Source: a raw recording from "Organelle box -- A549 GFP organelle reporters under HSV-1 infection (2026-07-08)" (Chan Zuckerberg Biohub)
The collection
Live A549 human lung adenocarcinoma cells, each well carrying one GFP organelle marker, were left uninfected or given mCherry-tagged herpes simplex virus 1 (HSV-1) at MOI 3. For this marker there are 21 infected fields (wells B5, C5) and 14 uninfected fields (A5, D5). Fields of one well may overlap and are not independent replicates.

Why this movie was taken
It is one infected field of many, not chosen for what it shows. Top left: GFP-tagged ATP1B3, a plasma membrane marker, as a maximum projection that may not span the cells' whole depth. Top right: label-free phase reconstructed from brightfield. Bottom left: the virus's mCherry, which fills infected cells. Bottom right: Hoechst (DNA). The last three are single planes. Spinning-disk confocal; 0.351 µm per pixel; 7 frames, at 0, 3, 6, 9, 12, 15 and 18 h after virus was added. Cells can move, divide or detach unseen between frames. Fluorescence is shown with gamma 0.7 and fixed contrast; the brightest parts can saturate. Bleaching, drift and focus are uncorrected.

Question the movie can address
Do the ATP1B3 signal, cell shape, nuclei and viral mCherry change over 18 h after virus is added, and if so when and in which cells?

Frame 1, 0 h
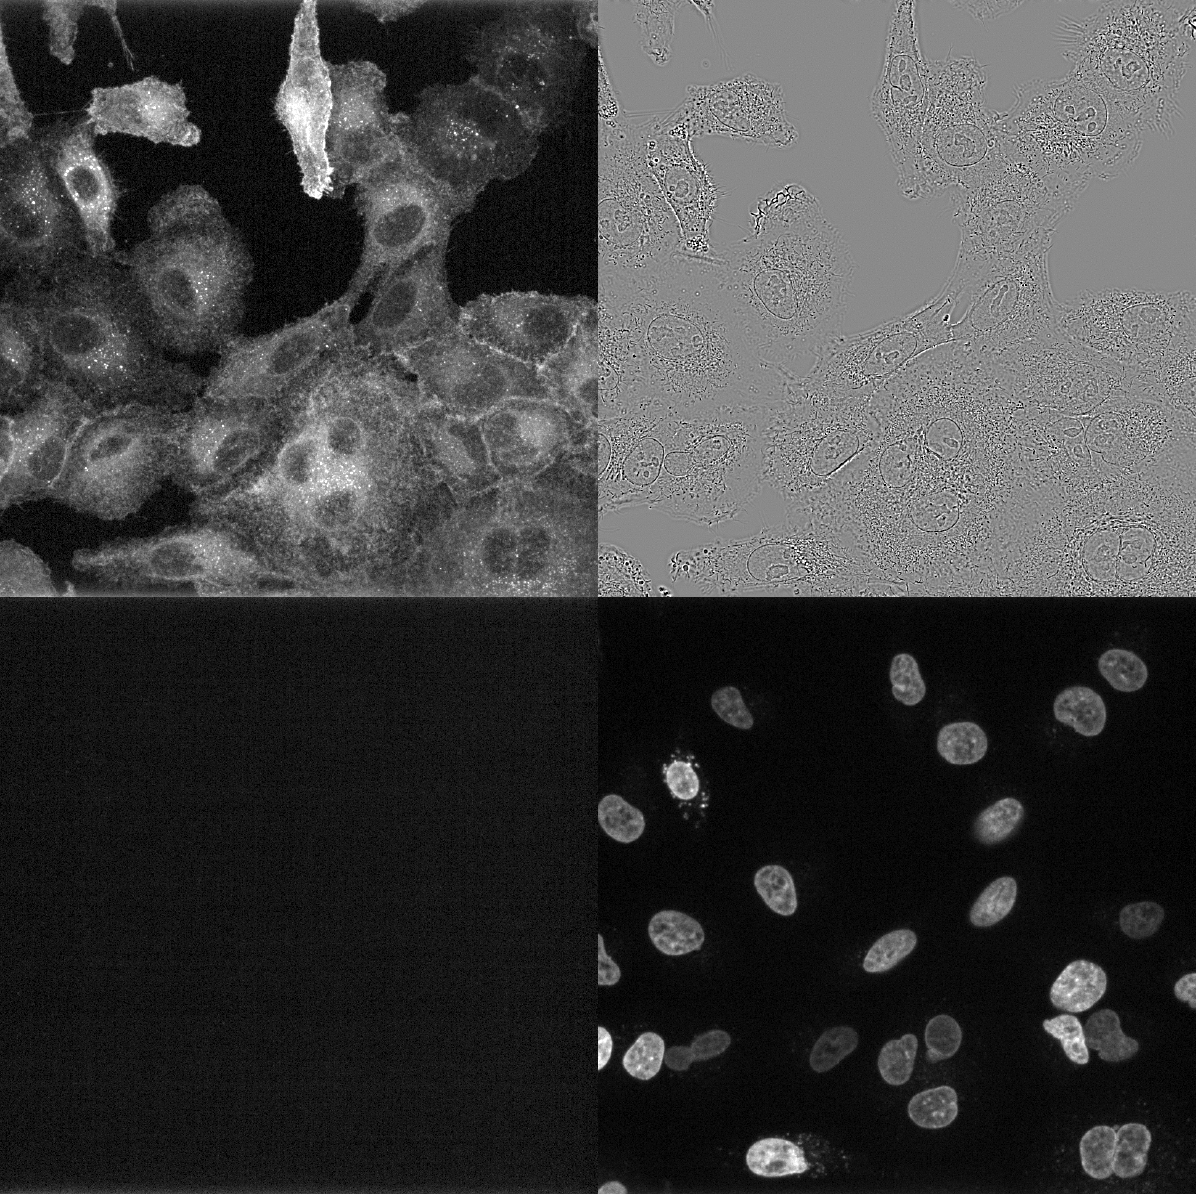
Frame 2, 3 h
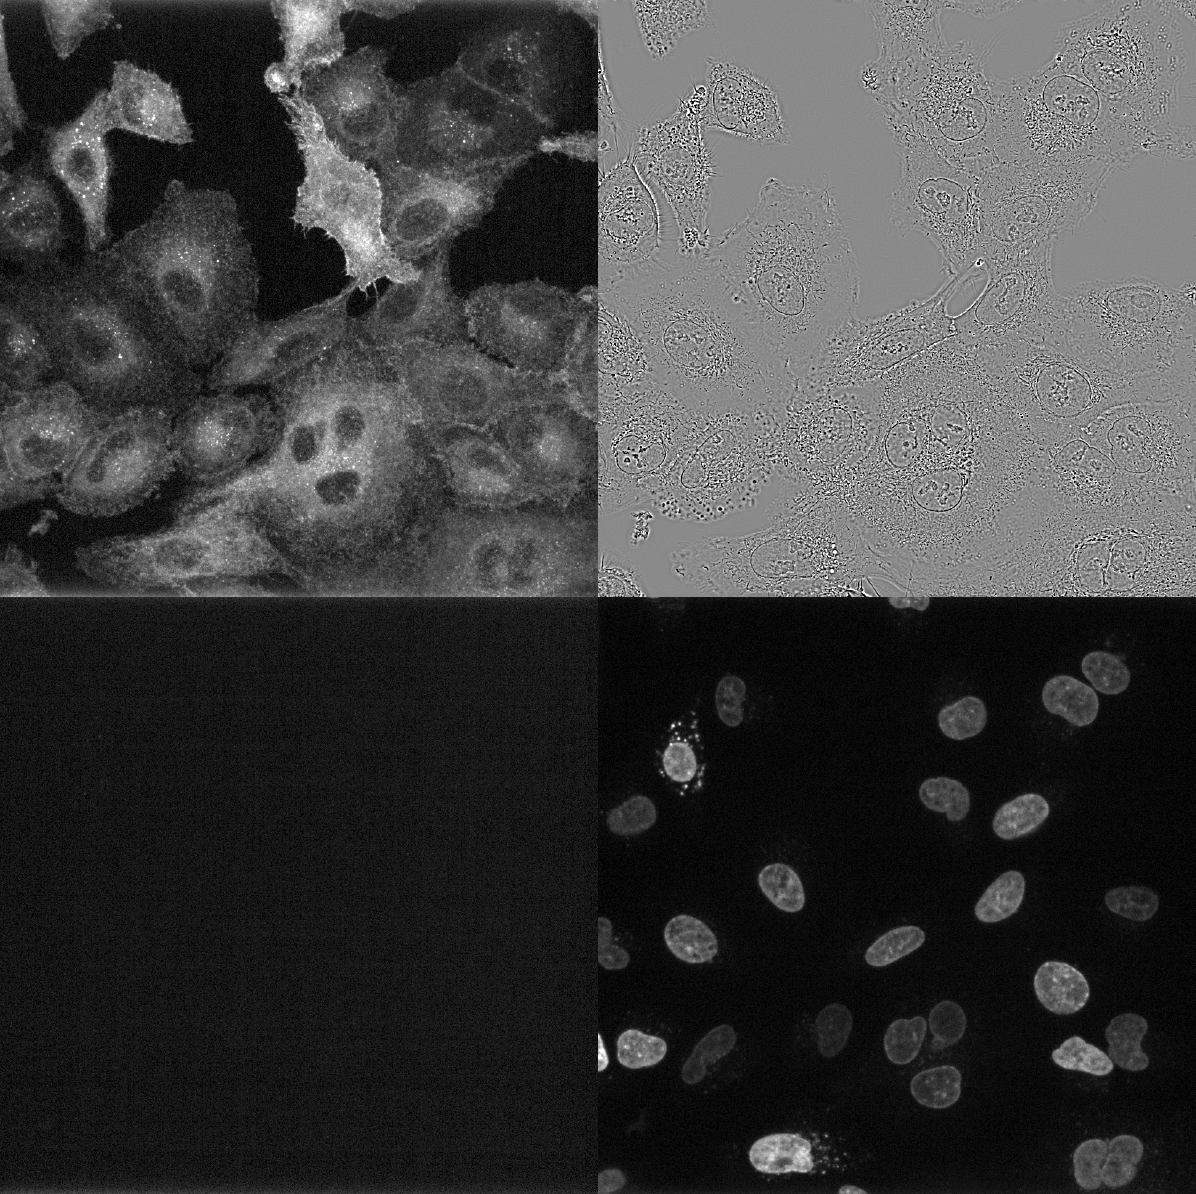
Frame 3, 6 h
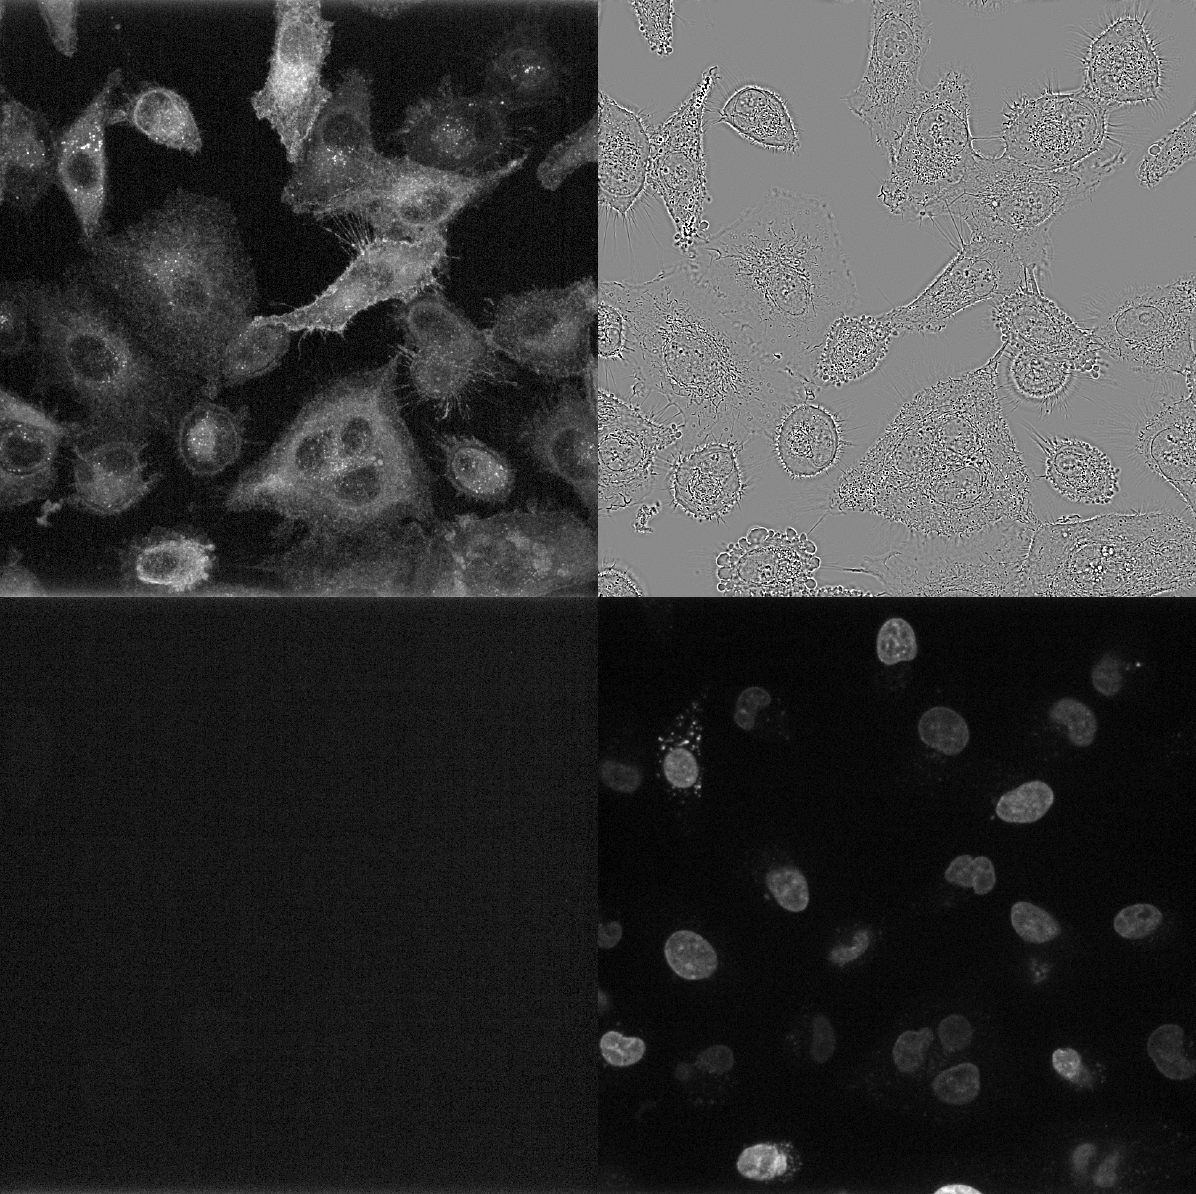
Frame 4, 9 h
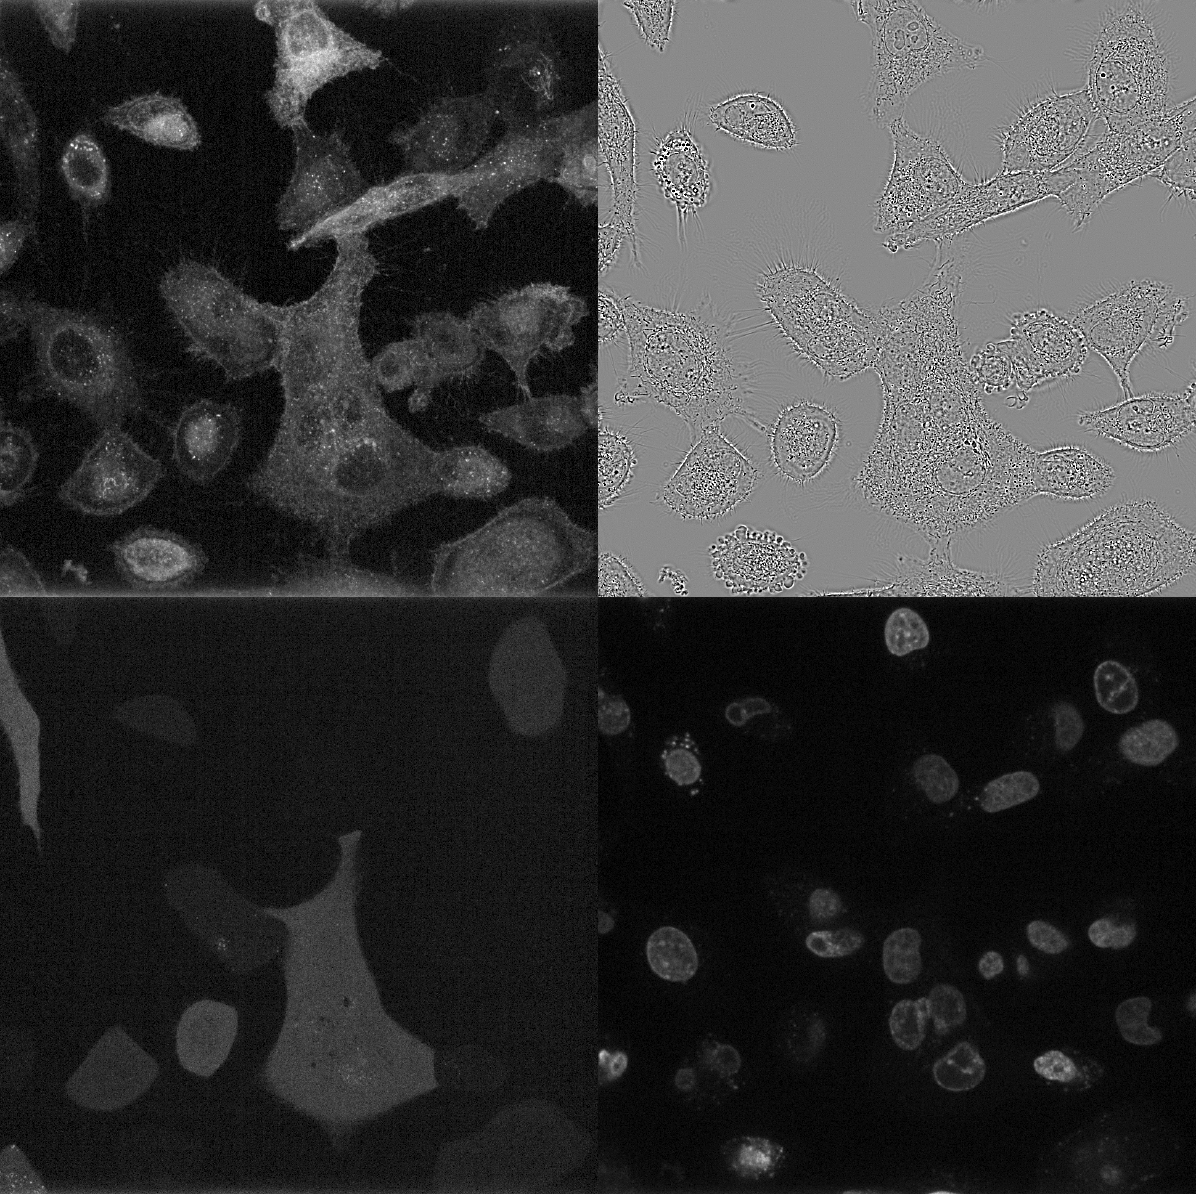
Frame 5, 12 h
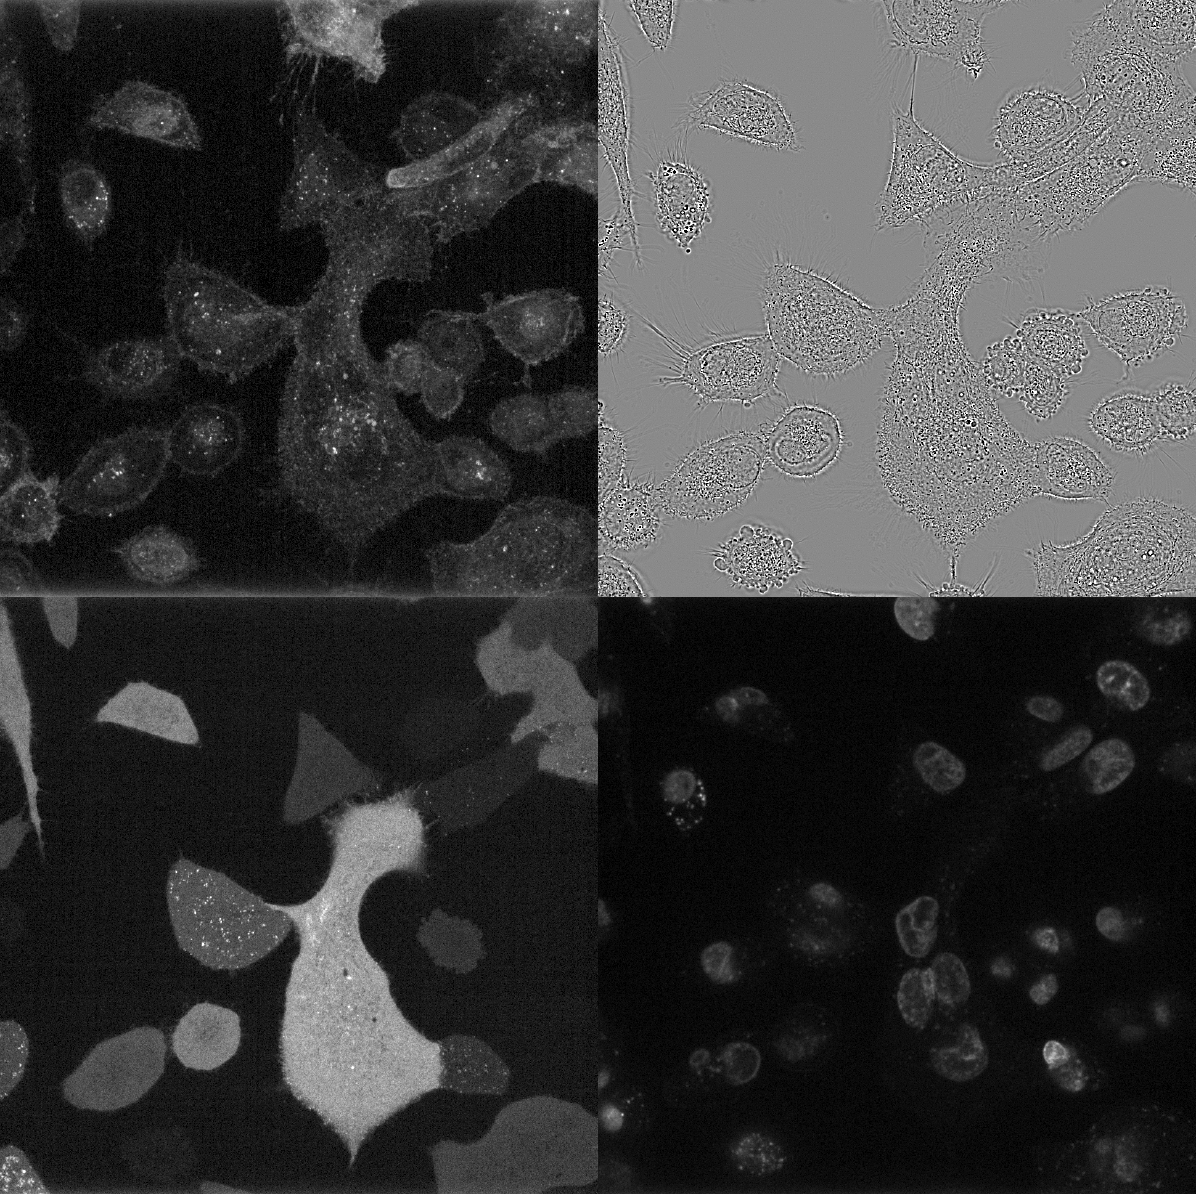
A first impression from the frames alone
ATP1B3-GFP loss begins before viral mCherry is detectable in most cells and far exceeds the loss in controls. The earlier measurements give a fall of more than a third by 6 h, against about 15% in two uninfected fields. By 18 h about one-third of the signal remains, against 73-80%. An early start would fit an entry or immediate-early effect, such as host shutoff by virion proteins, rather than late viral product. Loss of a Na+/K+-ATPase subunit could also affect cell volume. Retraction changes cell thickness and projection, so the change in signal is not yet a change in protein amount.

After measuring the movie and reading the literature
Sodium pump signal fades before viral marker shows
In three movies of lung cells given herpes simplex virus, the fluorescent signal from a sodium-pump subunit was already low by 6 to 9 hours in most cells where the virus's red marker could not yet be detected, and fell to about a fifth by 18 hours, while three uninfected movies kept 69-86%.

The tests that would turn this signal loss into a protein loss, a full-depth sum and another GFP marker, could not be run: the movies hold maximum projections of ATP1B3 only.

What is seen is firm within six movies. A549 cells carrying GFP on this sodium pump subunit keep 60-63% of their mean signal 6 h after HSV-1 is added and 17-23% at 18 h; controls keep 78-84% and 69-86%. All three infected fields, from two wells, agree. The choice of background or median does not change this, but raw gamma-encoded grey levels give milder figures.

The loss precedes the viral marker. Among tracked cells without detectable mCherry, 51 of 64 lie below the control median at 6 h and 37 of 38 at 9 h; 29 of those 38 lie below the control 10th percentile. Nearly all nuclei, 87 of 89, are mCherry-positive by 18 h, so most of these cells were infected or about to be; that step is inferred.

The proposed entry or immediate-early cause is only compatible. Tracked cells show no resolved difference at 3 h, although field means are a little lower. mCherry must be made, mature and exceed a detection limit. In-plane Hoechst falls still earlier, so mCherry is a late sign.

Projection could have produced part of it. Rounding and depth change a maximum projection, and GFP tracks Hoechst weakly. Adjusting for Hoechst shrinks the infected/control factor from 0.81 to 0.87 at 6 h and from 0.56 to 0.66 at 9 h; at 12 h it is 0.45. The few cells with preserved Hoechst show no clear excess loss (n=14 at 6 h, n=4 at 9 h). Against an optical cause alone, cells still spread at 6 h show the loss (0.67 against 0.80) and masked area is then 92-102% of the start.

The simplest cause is shutdown of host protein supply with turnover of existing pump; it is inferred. Directed removal is the main biological rival. GFP spots visible late suggest internalisation, but their count at a fixed threshold falls. GFP loss does not correlate with later mCherry.

No paper comes with the data. The nearest I opened reports pump activity raised at 3 h and falling from 6 h in infected Vero cells. Proteomics reports loss of surface proteins, and HSV-2 single-cell work shows shutoff with little or no ICP4 detectable. What is left is a per-cell live timing for ATP1B3-GFP: a new case of a known kind.

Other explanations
1. Virus-directed removal of ATP1B3 or of membrane proteins in general, about 20%. For: related removal by pUL56 is published and bright GFP spots are visible by eye at 12-18 h. Against: my spot count at a fixed threshold falls in infected fields (61-78 to 17-23 per 10,000 pixels), so it does not support growing internal stores, although that count depends on overall brightness. No inhibitor tested.

2. Projection, rounding, depth or focus as the main cause, about 20%, and a probable contributor at 6 h. For: GFP and Hoechst ratios correlate at 6 h (rho 0.19-0.39); Hoechst adjustment removes part of the effect; infected cells with Hoechst at 0.7-1.3 of start show no clear excess loss at 6 h (0.73, n=14, against 0.77, n=60, p=0.16) or 9 h (0.90, n=4, against 0.85). Against: cells still spread at 6 h lose it (0.67, n=52, against 0.80, n=80), area at 6 h is 92-102% of start, and the adjusted factor is 0.45 at 12 h. Preserved Hoechst may instead mark cells at an earlier stage.

3. Bleaching, medium or well position, about 5%. Controls share the imaging and fall less, but infection and well are confounded (two wells each).

4. Masking by mCherry: does not explain the early phase, since mCherry-negative cells show it.

5. GFP level sets later infection speed: no correlation of GFP ratio at 6-9 h with mCherry at 9-18 h (rho -0.35 to 0.49, none significant). This also speaks against a simple viral-dose link.

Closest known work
Nearest, opened: PMC11360054 (passages). Na,K-ATPase activity in HSV-1-infected Vero cells is 50% above mock at 3 h, then falls at 6 h and is described as reaching 77.6% at 20 h. Same pump and similar onset; it measures enzyme activity in a population, not the beta-3 subunit, and the rise at 3 h has no counterpart here.

PMC7539533 (passages opened): HSV-1 proteomic time course in HaCaT cells with surface profiling at 6 h. Same: early change of surface proteins. Differs: mass spectrometry; no ATP1B3 passage found in the main text. Its tables could not be read and may list ATP1B3.

PMC7273502 (passages opened): ARPE-19 cells at 6-12 h; plasma membrane proteins among those most affected, all downregulated. ATP1B3 not in the passages found.

PMC6070287 (passages opened): HSV-2 single cells with undetectable or very low ICP4 already show deep shutoff of synthesis. Same principle; measures new synthesis.

PMC13644772 (passages opened): pUL56 and loss of neuronal ion channels.

PMC7925104 (abstract only): vhs and host transcription decline in HSV-1. Not opened.

Left as new: per-cell live timing of ATP1B3-GFP signal against viral mCherry in A549 cells, which I did not find in print.

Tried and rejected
Background taken from each image: fails in confluent control frames; fixed background used, and its choice matters little.

Effect by 3 h: not resolved in tracked cells.

Dose link between GFP loss and later mCherry: none found.

Hoechst as predictor of mCherry at 12 h: signs conflict between fields.

Internalisation by spot count: came out against a rise.

Restriction to preserved Hoechst: effect not resolved. Restriction to spread cells: effect survives.

Late tracks thin out to 11-13 per infected field, and some are probably wrong (one C5_1 cell jumps to 1.49 at 9 h), so 18 h values rest on field means.

Not runnable: full-depth sum, other markers, mutants, inhibitors, blots.

